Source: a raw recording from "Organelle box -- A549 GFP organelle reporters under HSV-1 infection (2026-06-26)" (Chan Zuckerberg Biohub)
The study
Live human lung adenocarcinoma cells (A549), each well carrying one GFP-tagged organelle marker, were filmed uninfected or infected with mCherry-tagged herpes simplex virus 1 at MOI 3. For this marker there are 9 uninfected fields (A4) and 32 infected fields (B4, C4).

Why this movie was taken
It is one uninfected control field, for comparison with infected wells; it was not chosen for what it shows and may be uneventful. Top left: GFP-tagged ACTB (actin cytoskeleton marker), a maximum projection that may not span the cells' whole depth. Top right: label-free phase, reconstructed from brightfield, one plane. Bottom left: viral mCherry channel, one plane; no virus was added here. Bottom right: Hoechst (DNA), one plane. Spinning-disk confocal, 0.352 µm per pixel. Seven frames, at 0, 3, 6, 9, 12, 15 and 18 h after virus was added to the infected wells; cells can move, divide or detach unseen between frames. Contrast is fixed, fluorescence has gamma 0.7, and the brightest parts can saturate. Bleaching, drift and focus are uncorrected. Fields of one well may overlap and are not independent replicates.

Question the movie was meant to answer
Without infection, what happens over 18 h to the ACTB signal, cell shape, cell number and nuclei?

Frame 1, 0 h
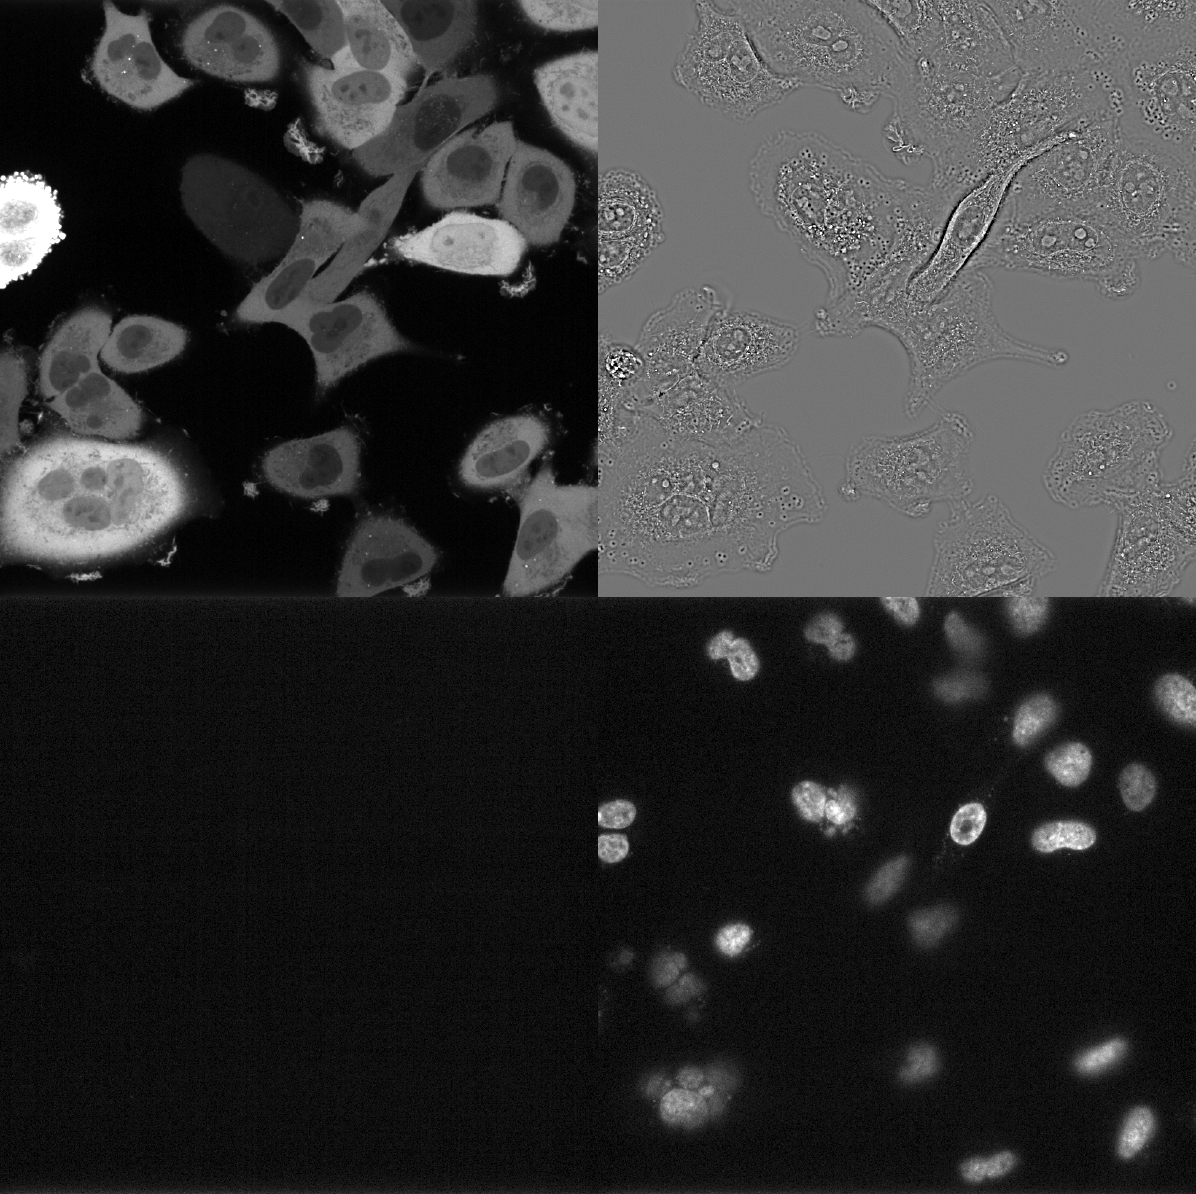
These A549 lung adenocarcinoma cells maintain their shape and crawl by cycling actin between a soluble monomer pool and filaments. Filaments assembling beneath the membrane push out lamellipodia and ruffles, while contractile bundles hold the cell in tension. GFP-ACTB reports both pools, so redistribution of signal matters as well as total brightness. This uninfected well sets the baseline for changes in actin, shape, number and nuclei that occur without HSV-1, and no cell carries viral mCherry signal.

At the start the cells are spread in a subconfluent layer: in phase they cover about 70% of the field, leaving open substrate to move into. Their thin outer lamellae are largely missing from the ACTB projection, which covers only about half the field, so a dark ACTB gap is not always bare substrate. Most ACTB signal is diffuse in the cytoplasm and weaker in nuclei, with few obvious stress fibres. Bright frilly ACTB patches lie on the lamella margins seen in phase, so most are probably ruffles or folded edges. Expression varies widely between neighbours, so brightness alone does not measure a cell's actin state.

The population is already irregular: many nuclei are lobed or paired, one huge, strongly expressing cell holds a cluster of unequal nuclei, and a dim, granular cell has two large nuclei plus small extra bodies, suggesting earlier failed divisions. A very bright bead-fringed area with two nuclei is flat in phase, either one binucleate cell or two apposed cells. A narrow, refractile spindle cell has a compact, rim-stained nucleus, perhaps stressed. Between cells at the left lies a round granular body about 12 µm across with weak Hoechst stain, possibly a corpse. No mitotic figure is clear.

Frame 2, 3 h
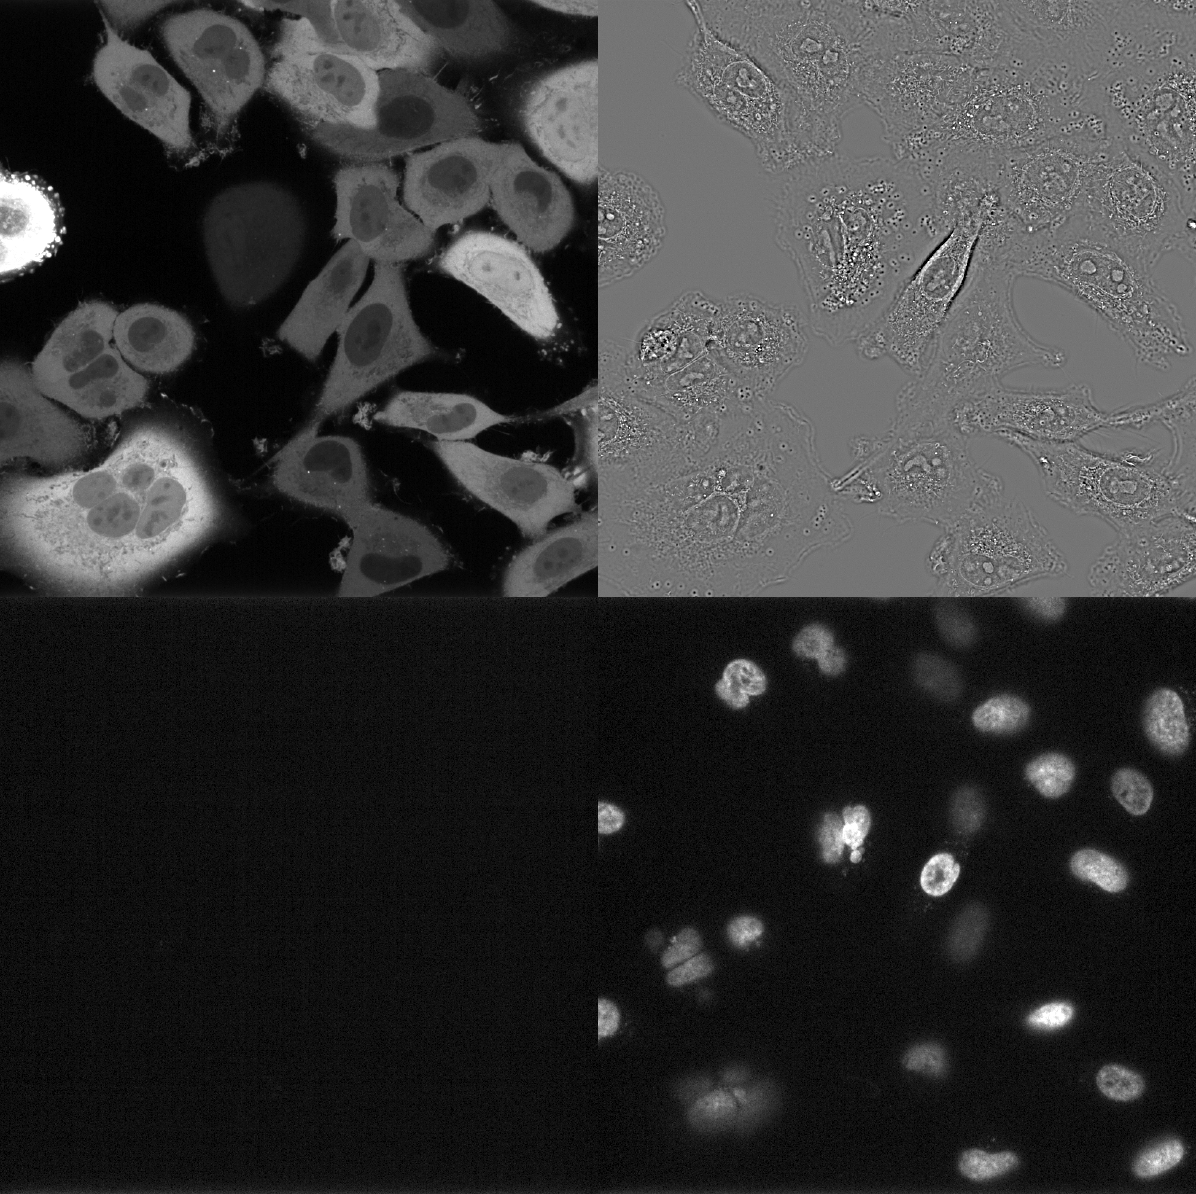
The uninfected cells spent these 3 h crawling and reshaping, which needs actin to push some edges out while contraction pulls others in. One compact oval cell moved about 23 µm and now trails a thin process. The brightly expressing cell beside the central group pulled in its narrow tail and now stretches in a new direction, so its polarity is not fixed. The giant multinucleate cell also shifted and became angular, keeping its nuclei clustered. Spreading and migration raised the cell-covered area in phase from about 72% to 82%.

Bright frilly patches that look detached in ACTB mostly sit at the edges or tips of thin sheets visible in phase. They are therefore more likely ruffles or folded margins of living lamellae than shed remnants, though some could be left by retraction.

The granular body that lay between cells at the left now lies within the ACTB outline of a neighbouring cell, pressed against its nucleus. That cell has probably engulfed it, or at least crawled over it.

ACTB stays mostly diffuse with few clear stress fibres, but the projection misses much of the thin lamella, where motile actin would assemble. The refractile spindle cell moved about 20 µm and shortened without fragmenting; its rim-stained nucleus persists, so rapid death looks less likely. No mitotic figure or clear division appears; small changes in nuclear count can come from cells crossing the field edge.

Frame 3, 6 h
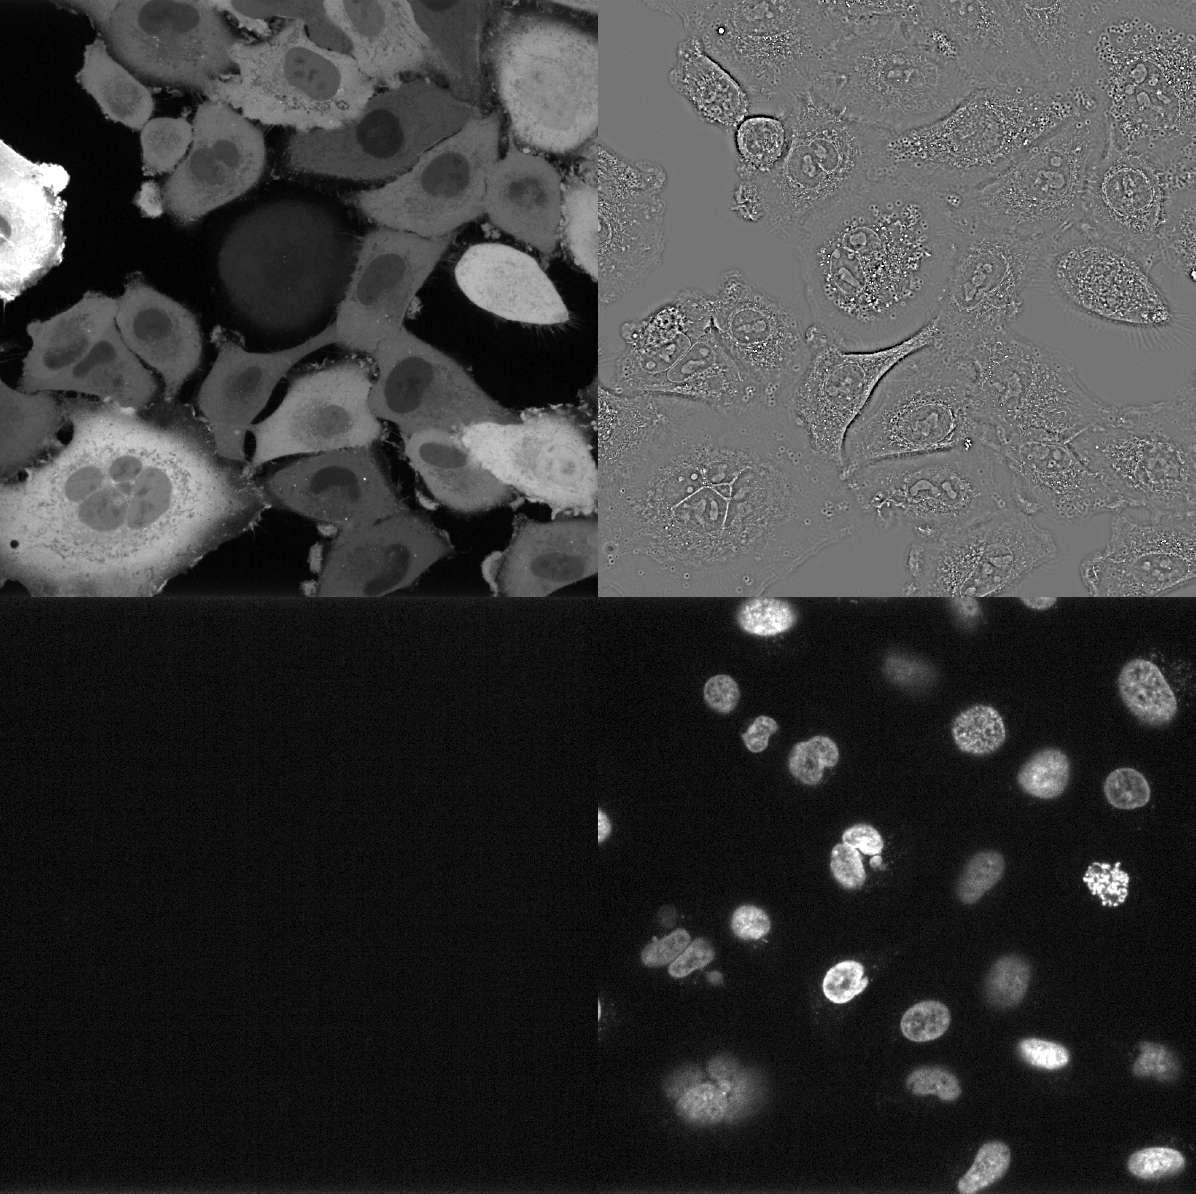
Cells are now visibly cycling: the bright cell right of the central group has entered mitosis, probably prometaphase. Its chromatin has condensed into a cluster of separate clumps, its nucleoli and nuclear outline are gone, and ACTB fills the former nuclear area, as expected once the envelope breaks down and the pools mix. Its smooth body, edged by fine fibres that probably keep it anchored as it rounds, argues against apoptosis. A dimly expressing cell in the upper central group is probably in prophase: its chromatin has become evenly beaded and its nucleoli have vanished in phase, yet its nucleus still excludes ACTB, so the envelope has not opened.

Near the upper left, a cell with a lobed nucleus was probably replaced by two smaller cells with separate nuclei, one still round and refractile. Division is likely but was not seen, and the rounder cell's lobed nucleus and nearby blebs leave its fate open.

The spindle cell moved about 50 µm and spread between neighbours, so its rim-stained nucleus did not signal imminent death. The thick, ACTB-visible part of the dim, vacuolated multinucleate cell became disc-shaped. Spreading and migration are closing gaps, with about 89% of the field now covered in phase. The larger rise in ACTB-covered area also reflects thin margins coming into the projection. Interphase ACTB stays mostly diffuse.

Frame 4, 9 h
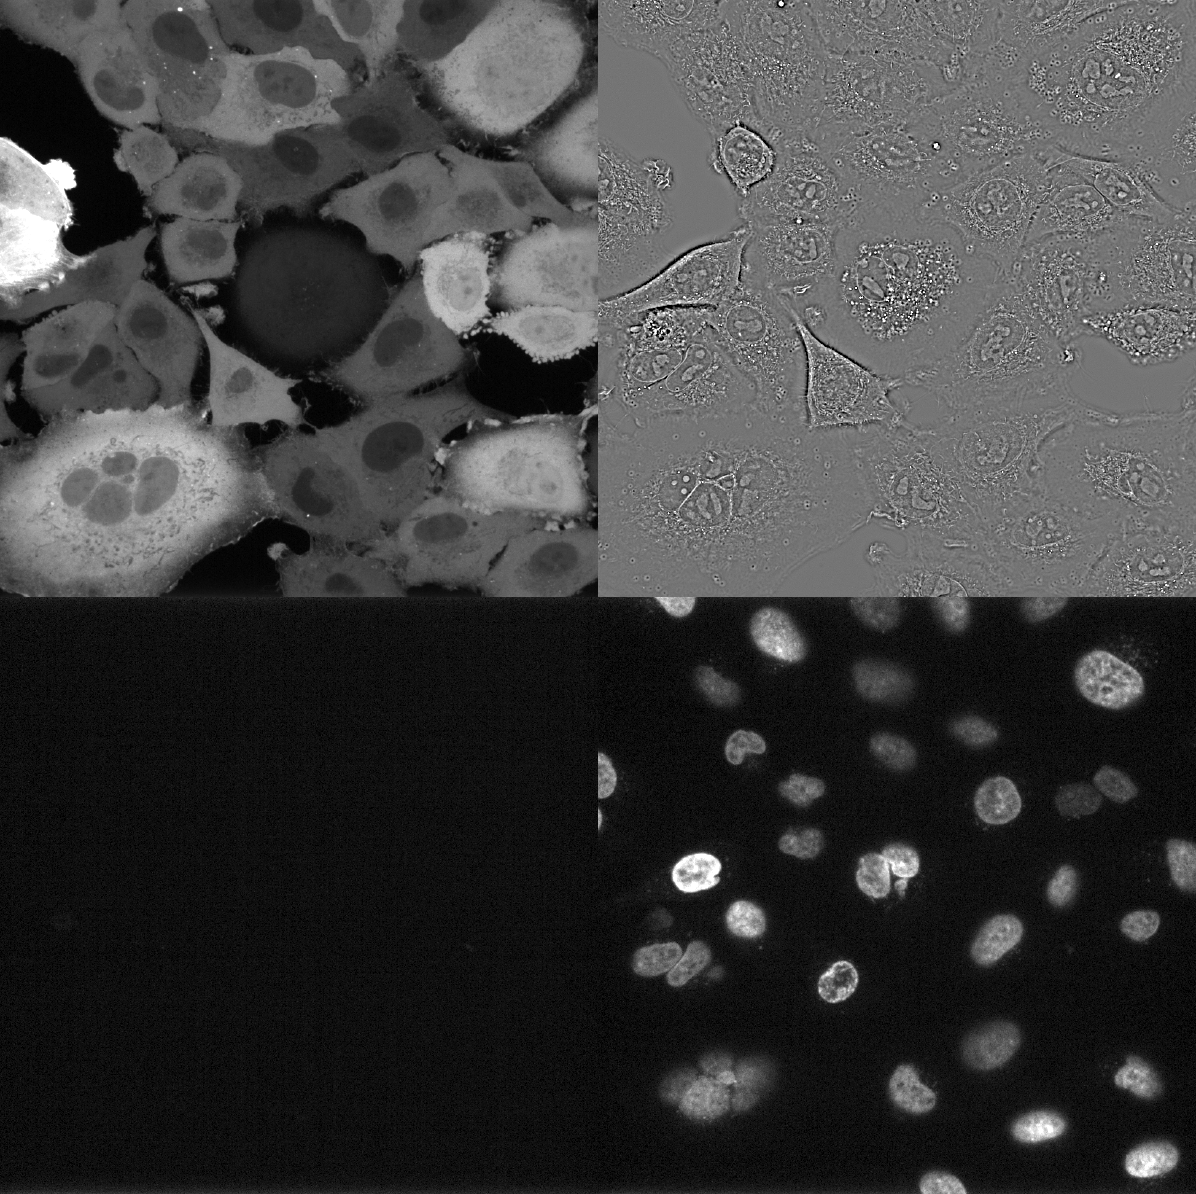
The mitotic cell has now completed division: within 3 h it was replaced by two smaller, equally bright daughters with separate interphase nuclei. Their nuclei again appear darker than the cytoplasm in the ACTB channel, consistent with rebuilt envelopes. Their knobbly, spiky margins probably reflect cortical actin remodelling as they respread.

Three other divisions are likely. The dim cell with beaded chromatin has been replaced by two equally dim cells with smaller nuclei and nucleoli, so its prophase probably ran to completion. The cell with the lobed nucleus above the vacuolated cell has given way to two matched cells along a straight border, and a round-nucleus cell near the right to two neighbours with smaller, dimmer nuclei. Later mitotic stages fell between frames. Proliferation and spreading are therefore closing the gaps, and cells cover about 95% of the field in phase.

The upper-left round cell persists, still refractile with a curved nucleus, while its probable sister has spread. The spindle cell has probably crawled about 65 µm farther left, recognisable by its dim ACTB and bright notched nucleus. The brighter triangular cell is a different one, its former neighbour, now about 34 µm away. Its chromatin has gathered into rim and clumps and its nucleoli are no longer clear in phase, so it may be entering prophase. Interphase ACTB remains mostly diffuse.

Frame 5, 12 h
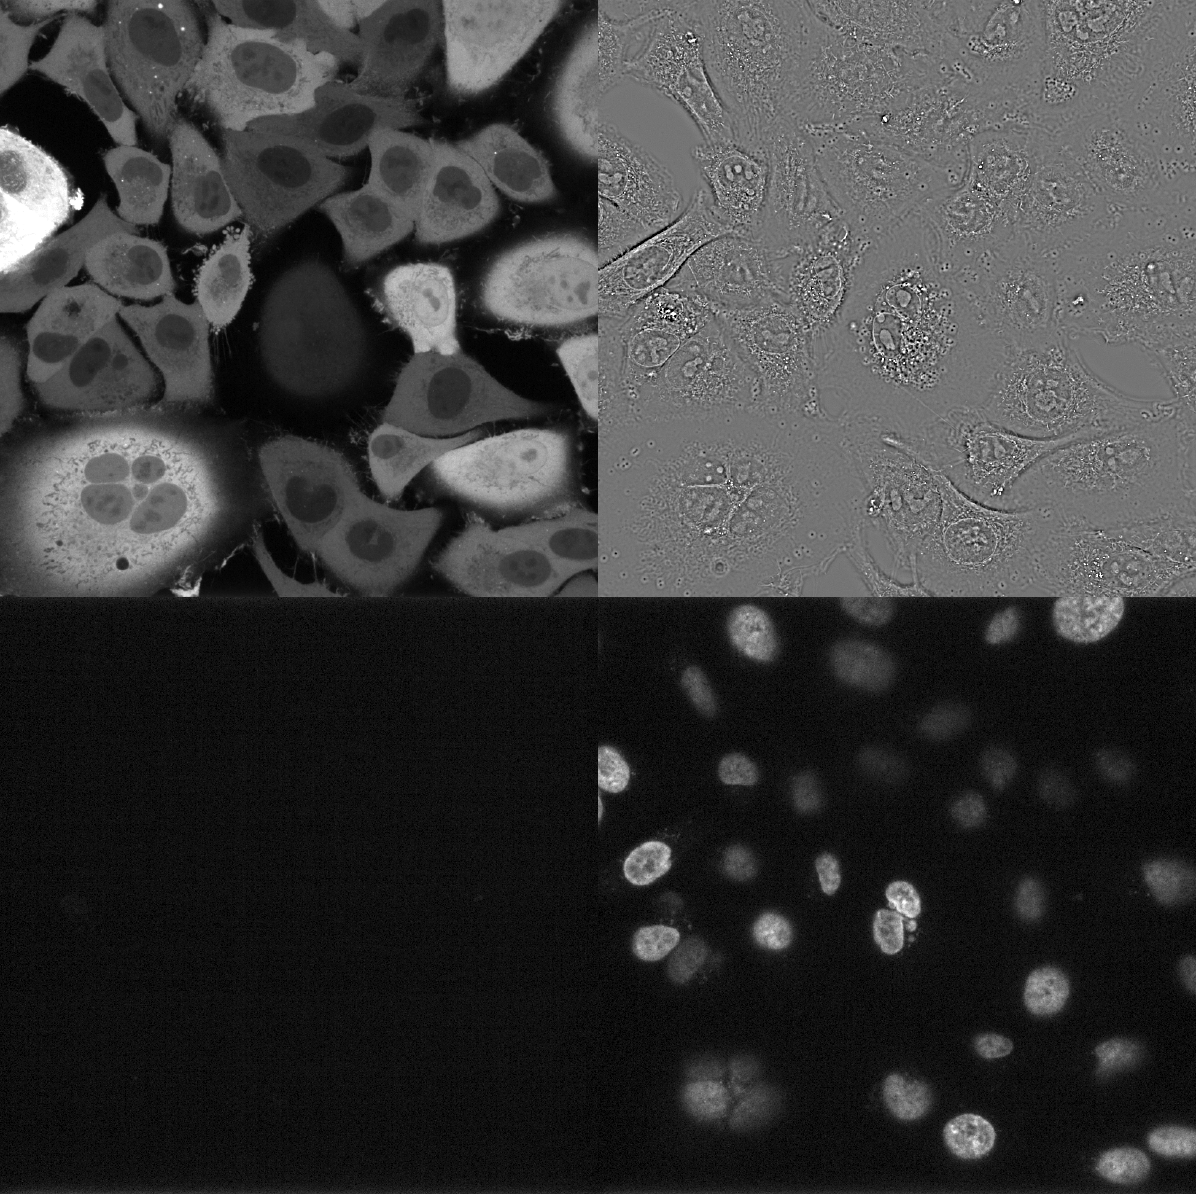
The cells continue to divide, separate and respread. In the upper-right cluster, the cell with a bright round nucleus has probably divided: two adjacent cells with smaller, dimmer nuclei occupy its place, although mitosis was not seen. The earlier matched pair has lost its straight shared border as the cells moved apart. The bright mitotic daughters have separated from about 30 to 60 µm, with smoother margins, as expected once respreading ends.

The triangular cell with clumped chromatin has probably divided too. Its site is empty, and two small cells of similar ACTB brightness have appeared, each with a nucleus about 60% the area of its nucleus: a spiky spindle about 40 µm to one side and a small cell wedged between neighbours about 60 µm away. The spindle's knobs resemble the margins of the earlier fresh daughters. Mitosis was unseen and the pair lie about 85 µm apart, so retraction of the triangular cell into the spindle is not excluded.

The upper-left round cell has flattened and lost its refractile halo, so it was not dying. The former refractile spindle cell persists at the left with its nucleus intact.

The vacuolated multinucleate cell looks narrower and more granular, suggesting contraction or stress, not proven death. A focus shift exaggerates the ACTB gaps, since in phase cells cover about 98% of the field, and probably contributes to Hoechst dimming. ACTB remains mainly diffuse, and no cell fills with viral mCherry.

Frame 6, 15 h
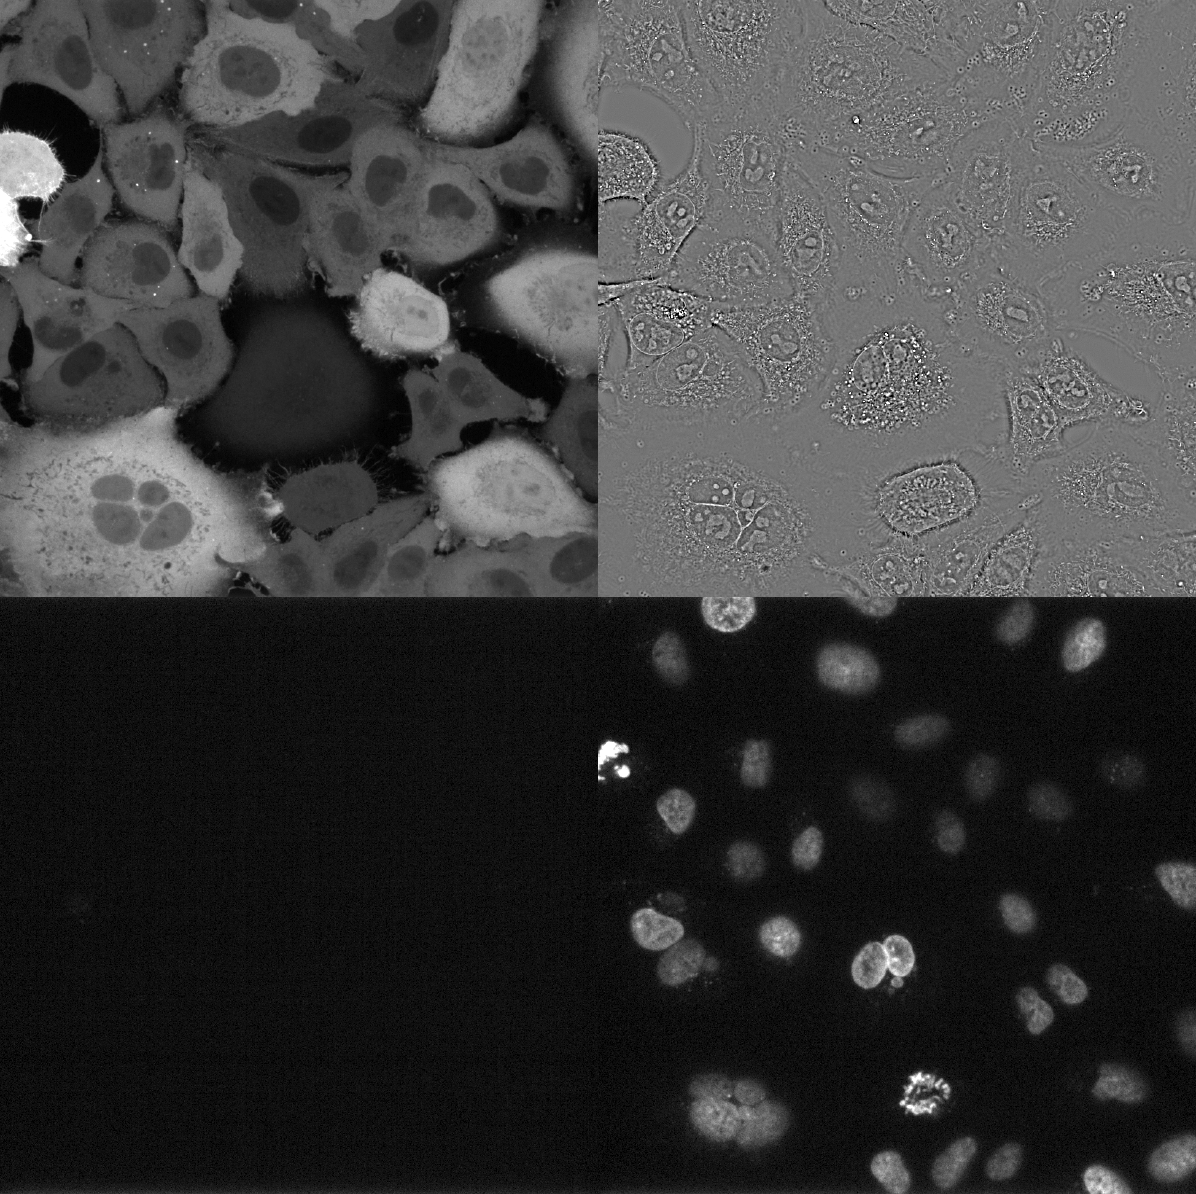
The uninfected cells are still entering and completing mitosis late in the movie. Below the vacuolated cell, one of a former adjoining pair has rounded, its chromosomes condensed into a ring typical of prometaphase. ACTB fills its former nuclear area, and fine retraction fibres hold its place as the cortex rounds. Nearby, the cell with a large round nucleus has probably divided into two dim cells with smaller nuclei that match its ACTB brightness. Its small, brighter neighbour can no longer be identified. At the left edge, one of two adjoining very bright cells has also rounded and its nuclear shadow has vanished. Its fibre-fringed margin favours mitosis, but its intensely stained, irregular chromatin clumps leave abnormal division or death possible.

Other cells respread: the spiky spindle, a probable new daughter, has lost most of its knobs and wedged smoothly between neighbours. The vacuolated multinucleate cell has widened into a triangle, so its earlier narrowing was reversible rather than a step toward death, though it stays granular with small extra nuclear bodies. Interphase ACTB remains mostly diffuse.

